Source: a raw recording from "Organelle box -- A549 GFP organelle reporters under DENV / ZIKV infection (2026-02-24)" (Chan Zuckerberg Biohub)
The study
Live A549 human lung adenocarcinoma cells, each well carrying one GFP-tagged organelle marker, were imaged in 3D every 6 h on a spinning-disk confocal, in two uninfected wells, one Dengue-infected well and one Zika-infected well. The collection allows organelles and cell state to be compared with and without infection.

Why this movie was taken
It is one uninfected control field, from well B3; 17 control fields (wells A3 and B3) and 9 per virus were filmed with this marker. Left: GFP-tagged VPS35, a marker for retromer/endosomes, as a maximum projection that may not span the cells' whole depth. Right: label-free phase, one plane, same field. There are only 4 frames, at 0, 6, 12 and 18 h after the first frame; cells can move, divide or detach unseen between them. Scale 0.352 µm per pixel. Fluorescence is reduced in size and shown at fixed contrast with gamma 0.7; the brightest parts can saturate. Bleaching, drift and focus are not corrected. Machine-predicted nucleus and membrane channels are not shown. Fields of one well may overlap and are not independent replicates. Nobody chose this field for what it shows.

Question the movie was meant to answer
Without virus, what do the VPS35 signal and the cells look like over 18 h, and does anything change, as a baseline for the infected wells?

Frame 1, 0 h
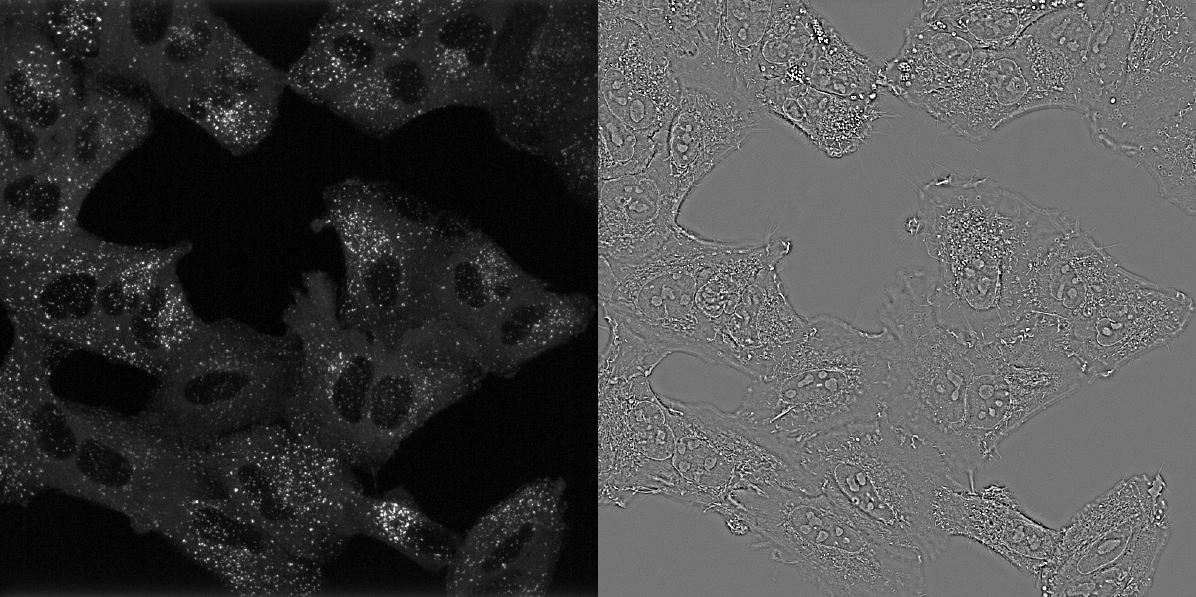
These A549 lung epithelial cells are sorting endocytosed cargo through endosomes marked by VPS35, the core of the retromer coat. From other work, VPS35 binds VPS26 and VPS29, is recruited from the cytosol with the help of Rab7 and SNX3, and rescues receptors from lysosomal degradation by sending them to the Golgi or back to the plasma membrane. Dengue and Zika viruses enter through endosomes, so this uninfected field asks how far the compartment and the cells change on their own over 18 h.

At the start, the cells keep VPS35 in two pools: many discrete puncta, which are probably retromer-coated endosomes, and a fainter cytosolic haze that leaves the nuclei dark. In many cells the puncta gather beside the nucleus, as expected if dynein carries endosomes toward the microtubule-organizing centre, while others scatter them widely. One small, compact cell packs them especially densely, although its thickness may add to that in projection.

The cells form spread, subconfluent islands with intact nuclei and clear nucleoli in phase, and none is obviously rounded for mitosis. At the central gap, one cell extends a broad, ruffled lamella containing cytosolic VPS35 but few puncta, which suggests it is poised to migrate into open space.

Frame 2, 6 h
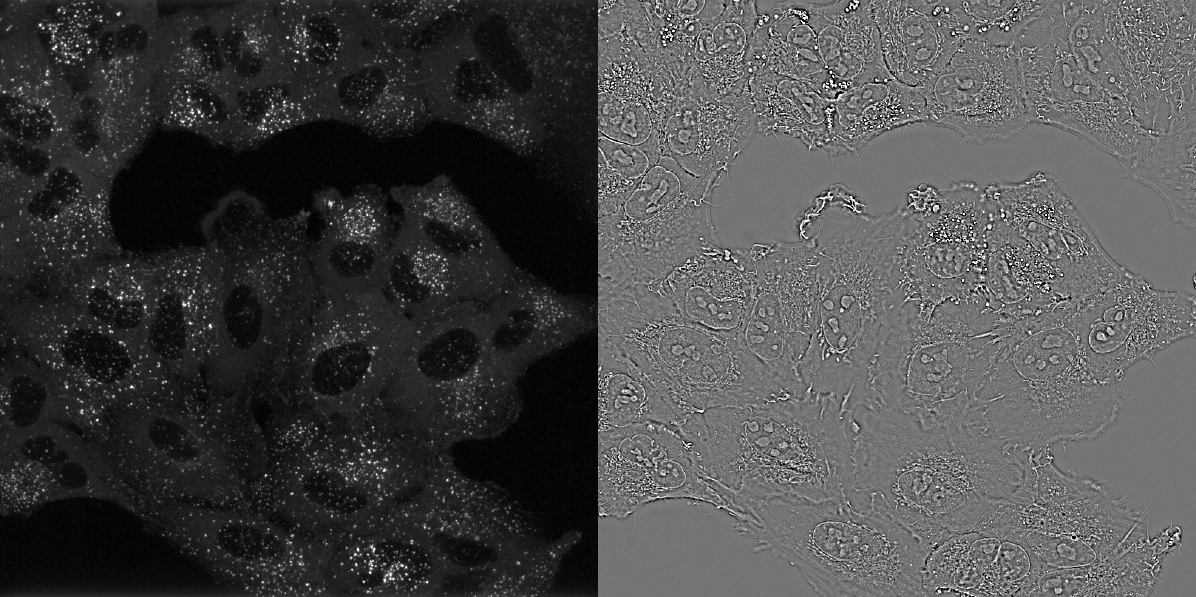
The A549 cells are spreading and migrating into the open space, which falls from about 27% to 16% of the field, while VPS35 stays on discrete endosomal puncta with a cytosolic background. They have closed the small hole in the left-hand sheet and narrowed the central and lower-right gaps. At the central gap, a cell leads with a thick, ruffled margin that holds diffuse VPS35 but few puncta. This supports the migration suggested earlier, though with 6 h unseen I cannot be sure it is the same cell. The protrusion is probably driven by actin, with the endosomes kept mostly behind the front.

Several cells near the gap hold their puncta in tight clusters beside the nucleus, while neighbours keep them scattered. Two of them flank a beaded cleft close to where one granular cell already held an equally dense cluster at 0 h, so they may be its daughters after an unseen division. Across the field the puncta are no more clustered than before. Dynein transport or cell rounding and thickening could explain the tight clusters, so juxtanuclear clustering alone would not indicate infection. Above the gap, two neighbouring punctate cells lie where one compact granular cell was conspicuous, possibly after another division.

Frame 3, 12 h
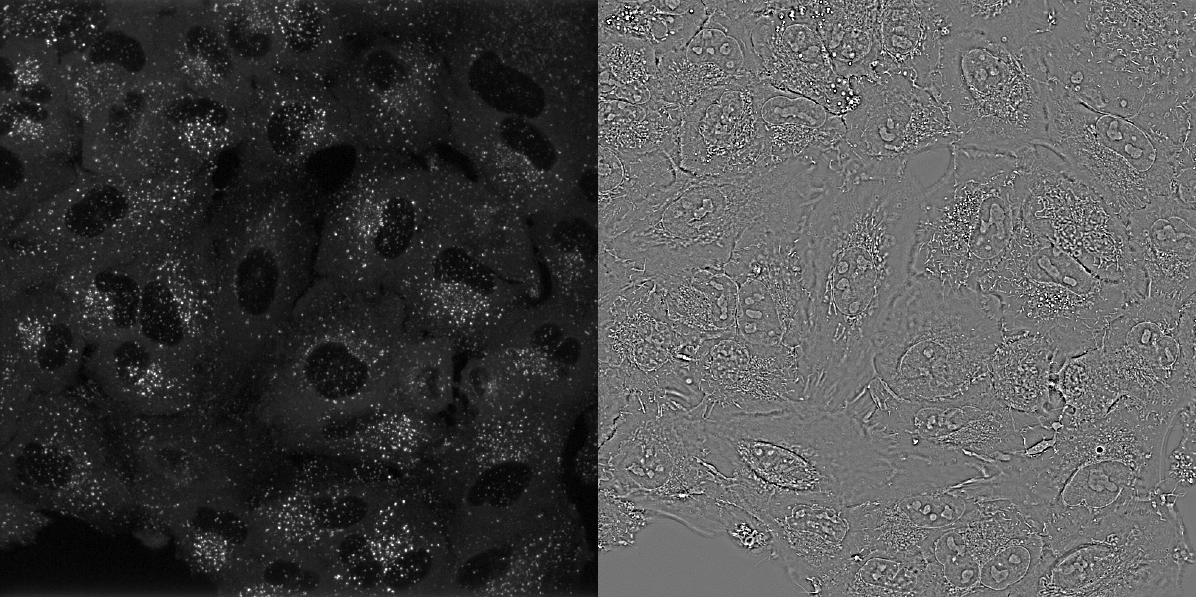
The A549 cells have nearly closed the sheet: fronts from both sides met across the central gap, leaving a small hole and narrow slits, and cells also filled most of the open space to the right. Only about 3% of the field stays bare, mostly one space at the lower left. Migration and spreading probably did most of this, with division adding cells.

One division is now well supported. Two small cells with small, indistinct nuclei face each other across a cleft, apparently joined by a thin bridge, as expected in late cytokinesis. They lie close to where a cell with a large nucleus sat at 6 h, probably their mother, though mitosis itself went unseen. Both daughters already hold VPS35 puncta, so the endosomes were shared out between them.

Near the former gap, another cell is probably in mitosis: VPS35 haze runs through its granular centre with no dark nucleus, and its puncta are scattered. It lies near a cell that held a tight cluster at 6 h. In other human cells, early endosomes gathered at the spindle poles disperse as mitosis proceeds [PMC6163544]. Beside it, two interphase cells keep their clusters against the nucleus, one looser and one still dense. Mitosis and spreading may therefore both loosen clusters locally, while VPS35 elsewhere keeps its two pools with no compartment-wide shift.

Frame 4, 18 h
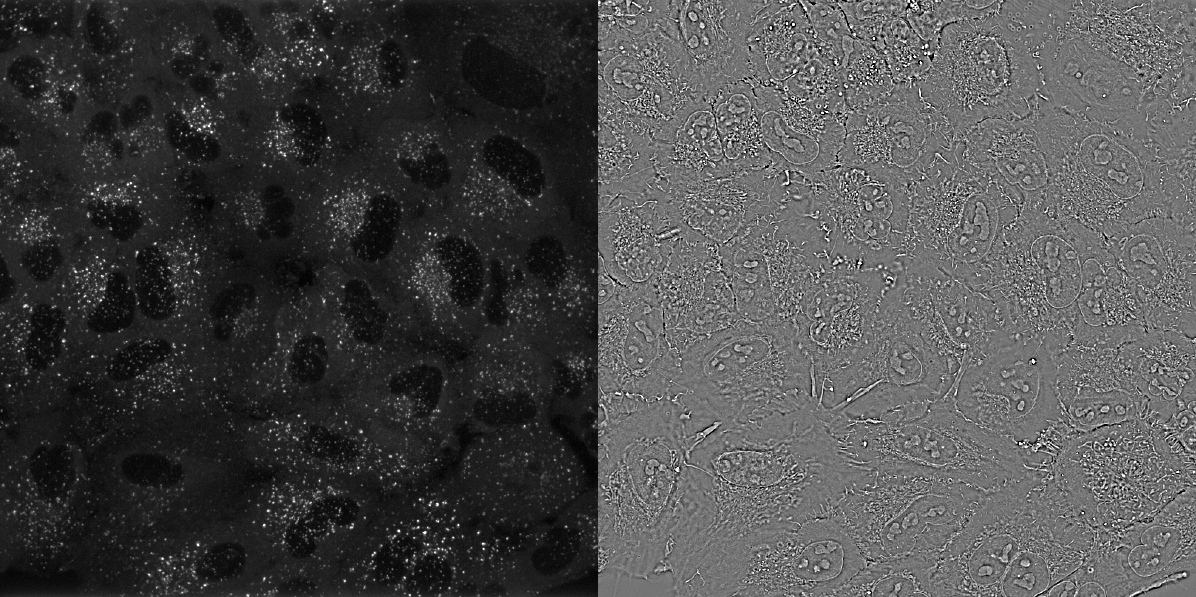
The A549 cells have made the sheet nearly confluent: they sealed the central hole and filled most of the lower-left space, leaving only narrow clefts. Many cells, including one beside the former gap, hold VPS35 puncta in juxtanuclear caps, but that cell's cap resembles its 12 h cluster, and puncta across the field are no more clustered than in the sparse sheet at 0 h. Crowding has therefore not visibly driven retromer endosomes toward the nucleus, although cell identities across 6 h are uncertain.

Proliferation continues. Where one elongated, puncta-poor cell lay, two cells with small, lobed nuclei and similarly faint puncta flank its former position, probably its daughters. Two other cells with small nuclei flank the place of the probable mitotic cell seen at 12 h, as expected if it divided, and at least one holds a juxtanuclear VPS35 group again. Near the earlier cytokinetic pair, two cells now have distinct, larger nuclei, consistent with completed division. At lower right, a broad granular cell lacks a dark nucleus and scatters its puncta through VPS35 haze, probably in mitosis after nuclear-envelope breakdown, although no chromosome mass is resolved.

VPS35 remains punctate and cytosolic throughout. Without virus, then, density, cell-cycle stage and nuclear shape all change, so infection effects should be judged against cells of matched density and cycle stage.

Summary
These A549 cells carry VPS35, the retromer core that, from other work, returns receptors from endosomes to the Golgi or plasma membrane. VPS35 stayed in two pools: discrete puncta, probably coated endosomes, and a cytosolic haze excluded from interphase nuclei. At 0 h the cells formed subconfluent islands, leaving about 27% of the field bare. By 6 h (16% bare) a cell led into the central gap with a ruffled, puncta-poor margin, and several cells nearby held tight juxtanuclear puncta, two of them possibly new daughters. By 12 h the fronts had met, leaving a small hole and a lower-left space (about 3% bare). A small-nucleus pair was apparently in late cytokinesis with puncta on both sides, and another cell was probably in mitosis with scattered puncta. By 18 h the sheet was almost confluent, further daughters were likely, and another cell was probably in mitosis. Migration, spreading and division, the last seen only as snapshots, would together explain closure. Endosome position varied from cell to cell, probably with cell shape, microtubule transport and cycle stage, while the two-pool distribution persisted.

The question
The movie answers partly. Without virus, VPS35 remains punctate and cytosolic in all four frames, with no compartment-wide loss, dispersal or aggregation. Detectable puncta stayed near 7 per 100 µm² of cell area, with a drift of about 6% that bleaching, focus or cell thickness could produce. Clustering of puncta did not rise as the sheet filled. The cells do change: they go from islands (0 h) through closing gaps (6 and 12 h) to a nearly confluent sheet (18 h), and they divide (12 h, probably also by 6 and 18 h). Two other control fields, one from each control well, also filled in and showed no rise in clustering, so these features are not peculiar to this field. Three fields cannot define the normal range or any difference from infected wells; the other controls and density-matched infected cells are needed.

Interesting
1. A puncta-poor cell probably led at 6 h, lay elongated in the former gap at 12 h, and was replaced by two similarly faint cells at 18 h. Low endosome load or VPS35-GFP expression might be inherited. Confidence is low to moderate, since lineage is inferred. Imaging every few minutes, with endogenous VPS35 and VPS26 staining, would test it.

2. Two closely apposed nuclei near the lower edge, amid dense VPS35 puncta, appear at 6, 12 and 18 h. They could belong to one binucleate cell after failed cytokinesis, or to adjacent sisters. Persistence is moderately sure, binucleation uncertain. A membrane dye and DNA stain in 3D would decide.

3. The probable mitotic cells at 12 and 18 h scatter their VPS35 puncta, while many interphase cells cap them beside the nucleus. Retromer endosomes may leave the juxtanuclear region in mitosis and regather in the daughters; in other human cells, early endosomes gathered at the spindle poles disperse as mitosis proceeds [PMC6163544]. The scattering is moderately sure, the cycle stage probable, the cause a guess. Imaging every few minutes with DNA and microtubule dyes, plus dynein inhibition after division, would test it.

